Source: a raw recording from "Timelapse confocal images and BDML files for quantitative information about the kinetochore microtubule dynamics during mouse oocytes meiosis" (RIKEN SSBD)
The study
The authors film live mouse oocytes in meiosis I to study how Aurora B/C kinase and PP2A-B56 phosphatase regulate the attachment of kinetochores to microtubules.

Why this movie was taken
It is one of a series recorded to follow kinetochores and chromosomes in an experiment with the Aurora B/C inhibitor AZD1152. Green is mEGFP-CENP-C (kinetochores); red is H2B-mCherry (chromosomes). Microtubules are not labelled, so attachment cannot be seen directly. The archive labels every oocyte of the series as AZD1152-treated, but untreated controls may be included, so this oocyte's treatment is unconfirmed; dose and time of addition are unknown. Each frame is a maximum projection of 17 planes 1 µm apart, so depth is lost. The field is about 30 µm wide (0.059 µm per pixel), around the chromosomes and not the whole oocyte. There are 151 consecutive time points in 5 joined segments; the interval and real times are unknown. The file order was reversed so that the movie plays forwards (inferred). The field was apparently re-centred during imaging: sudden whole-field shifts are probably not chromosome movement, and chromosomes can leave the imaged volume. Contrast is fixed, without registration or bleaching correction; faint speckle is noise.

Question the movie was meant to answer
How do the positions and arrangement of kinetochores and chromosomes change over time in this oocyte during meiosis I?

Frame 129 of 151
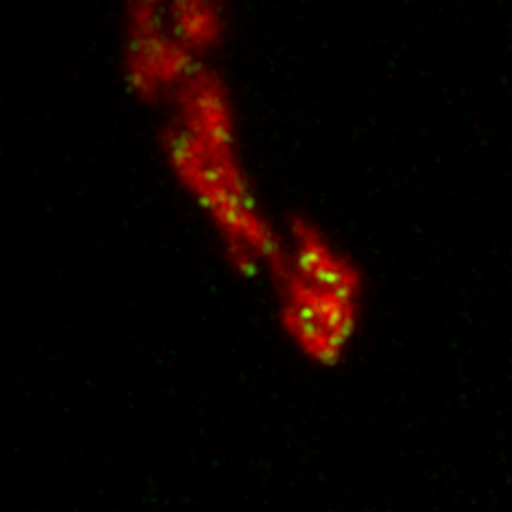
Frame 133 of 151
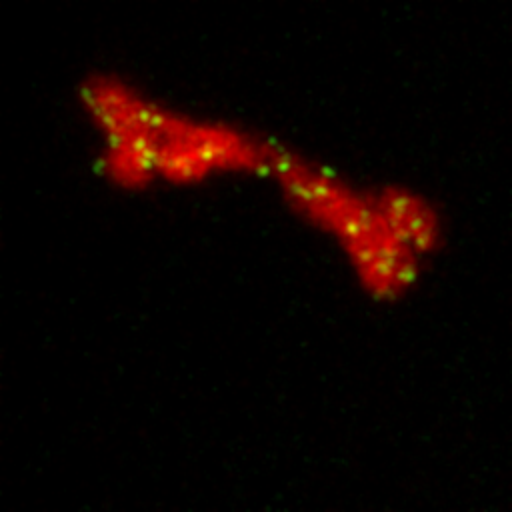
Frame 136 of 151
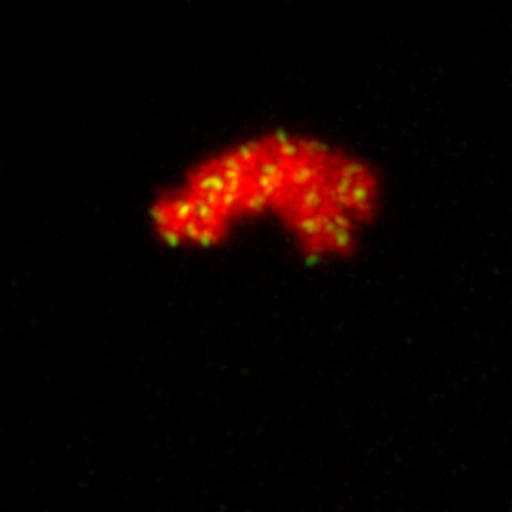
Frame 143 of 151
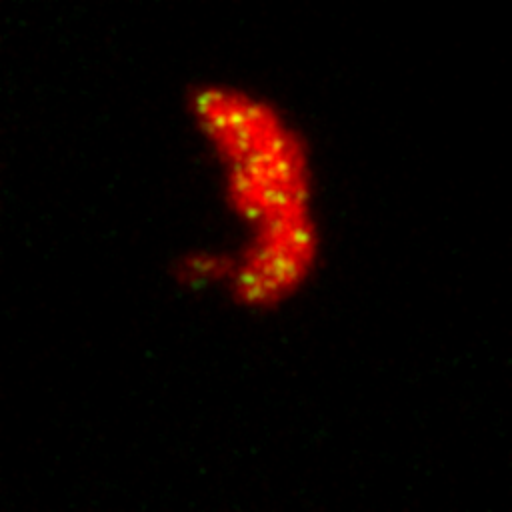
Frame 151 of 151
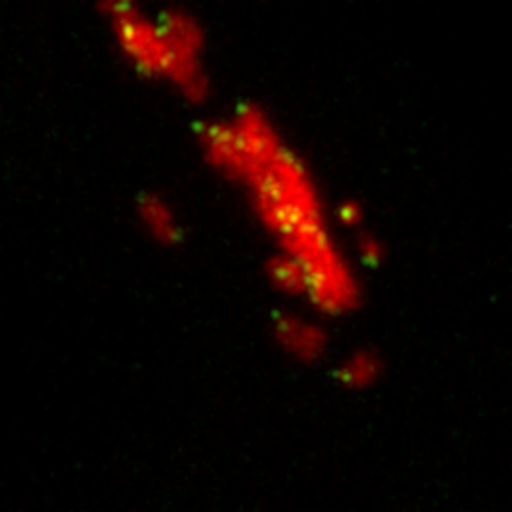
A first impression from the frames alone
Two partly separated chromatin sets draw back into one arc. Seen: an assembly about 22 µm long with a thin neck shortens stepwise to about 11 to 13 µm. The neck fills with chromatin before much of the shortening. Depth tilt cannot easily fill the neck, although it can add to later shortening. Inference: unresolved links recoiled, the spindle collapsed, or a polar body was retracted, as reported after loss of Aurora B and C activity [PMC3937256]. The early filling suggests chromatin flowed back into the bridge first.

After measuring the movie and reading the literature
Nearly divided egg chromosomes fall back together
In one of four filmed mouse egg cells, the chromosomes stretched into two clumps joined by a thin neck, then drew back into one mass and spread out again, which looks like a cell division that was started and not finished, although the cell edge and the drug status could not be checked.

In 1 of 4 oocytes, a nearly divided set of chromosomes drew back together. The cause and mechanism are untested: membrane, spindle, depth and drug status are all missing from the record.

The oocyte starts as a germinal vesicle and its chromosomes are still scattered at frame 116. From about 118 bivalents stretch along one axis without a plate, and by 131-133 most chromatin sits in two masses joined by a thin neck. Then the separation reverses.

The path from end to end falls from 25.5 um in frame 133 to 12.0 um in 138, and the neck widens from 2.3 to 4.8 um by 135. There are no repeated frames, and length varies by at most about 3 um with threshold, two outliers apart. Between 133 and 134 neck H2B density rises more than threefold while length falls 12%. A uniform tilt cannot do that, but a bend in depth or chromatin coming into focus could contribute in a maximum projection: total signal rises 13% in that step. Slow shortening had already begun, so 'filling first' is one interval. The neck holds a few kinetochores, fewer than even spacing would give. The final shortness at 138-139 coincides with loss of focus.

Afterwards the mass lengthens and sheds small chromosomes with close kinetochore pairs. H2B is back at its earlier level by 146, away from the border. Kinetochore spots, which dipped to 41-48, recover only once the mass touches the border. Loss of a set is therefore unlikely but not excluded. In the other 3 of 3 oocytes the chromosomes align and separate, sometimes with a straggler, and about half the signal leaves the field for good. They are followed for only about 3-8 frames after separation.

The simplest account is a division begun without alignment, not completed, with all chromosomes gathered again and perhaps entering a meiosis II-like state. I could not separate furrow release from spindle shortening or chromatin recoil. An earlier impression that one neck narrowed steadily failed on checking: the thinnest point before 131 is elsewhere. The drug is plausible, but all four movies carry the same label and 3 of 4 oocytes divided.

The outcome is known. Mouse oocytes without Aurora B and C activity start and then retract the polar body and become polyploid; the authors liken this to AZD1152 (PMC3937256; review PMC4534787). Two key primary papers could not be opened and the source paper was not found. What is left as new is kinetochore-level detail in one oocyte: a case of a known failure, not a new phenomenon.

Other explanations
These overlap, so the probabilities do not sum to 1; none was tested directly.
1. Spindle shortening or disassembly with no furrow formed (0.35). For: chromatin shortens along its own axis. Against: nothing measured. A single neck narrowing over time was not shown, so the data do not favour a furrow over this.
2. Elastic recoil of unresolved chromatin links (0.2 as main driver). For: bivalents strongly stretched at 120-126. Against: 3-6 kinetochores already lie near the neck minimum, so refilling does not need a tether; dyad-like chromosomes later suggest homologs had separated. Not excluded.
3. Depth or focus effects producing most of it (0.1). Uniform tilt cannot give a 3.2-fold rise for a 12% shorter projection. But a bend in depth, overlap, or a neck partly out of the stack could fill a maximum projection, and H2B rises 13% in that step. Against: CENP-C spots in the neck are in focus, and most shortening is in sharp frames (134-137).
4. Splice or frame-order error (0.02). Against: continuous shapes, no duplicates, germinal-vesicle start.
5. Photodamage or an unhealthy oocyte as the cause (0.2). The 3 other oocytes divided under similar imaging; the chromosomes here later spread out rather than only clumping.

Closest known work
Nearest, opened: PMC3937256 (Balboula and Schindler 2014, passages read). Dominant-negative Aurora C, which disrupts Aurora B and C in mouse oocytes, lets them begin polar body extrusion, fail cytokinesis and retract (Fig 8A, Movie S4; text likens this to ZM447439 and AZD1152) and become polyploid. Same: mouse oocyte, H2B-mCherry time-lapse, probable outcome. Different: there the polar body was seen in bright field, frames were 20 min apart and kinetochores were not labelled live; here no membrane is seen. Left as new: only the kinetochore-level view of the neck refilling, in 1 oocyte. Figures not seen.
PMC4534787 (review, passages read): kinase-dead Aurora C gives misalignment, premature segregation, failed cytokinesis and polyploid oocytes; high-dose AZD1152 or ZM447439 partly reproduces this.
PMC3816256 (Sgol2, passages read): AZD1152 with bivalent stretching and K-fibres; passages returned do not report this collapse.
PMC11461192 (Aurora knockouts, passages read) and PMC3878103 (MKlp2 inhibitor, passages read): polar body or meiosis I failure; no rejoining in the passages read.
Not openable: PMC2903667 (Yang 2010) and PMC2995614 (Sharif 2010), the primary papers most likely to show the same event.

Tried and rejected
Cell outline or polar-body lobe from background speckle: only faint dim corners, too weak to show a furrow or the cell edge. Following one neck from 127: rejected, because the thinnest point is at another place before 131 and the upper mass is cut by the frame edge; only 132-138 are fully usable. Kinetochore counts as ploidy: spots merge and split, so only a rough check, and it came out mixed. Duplicate, threshold and saturation artefacts: not supported. Depth: not testable without z-stacks.

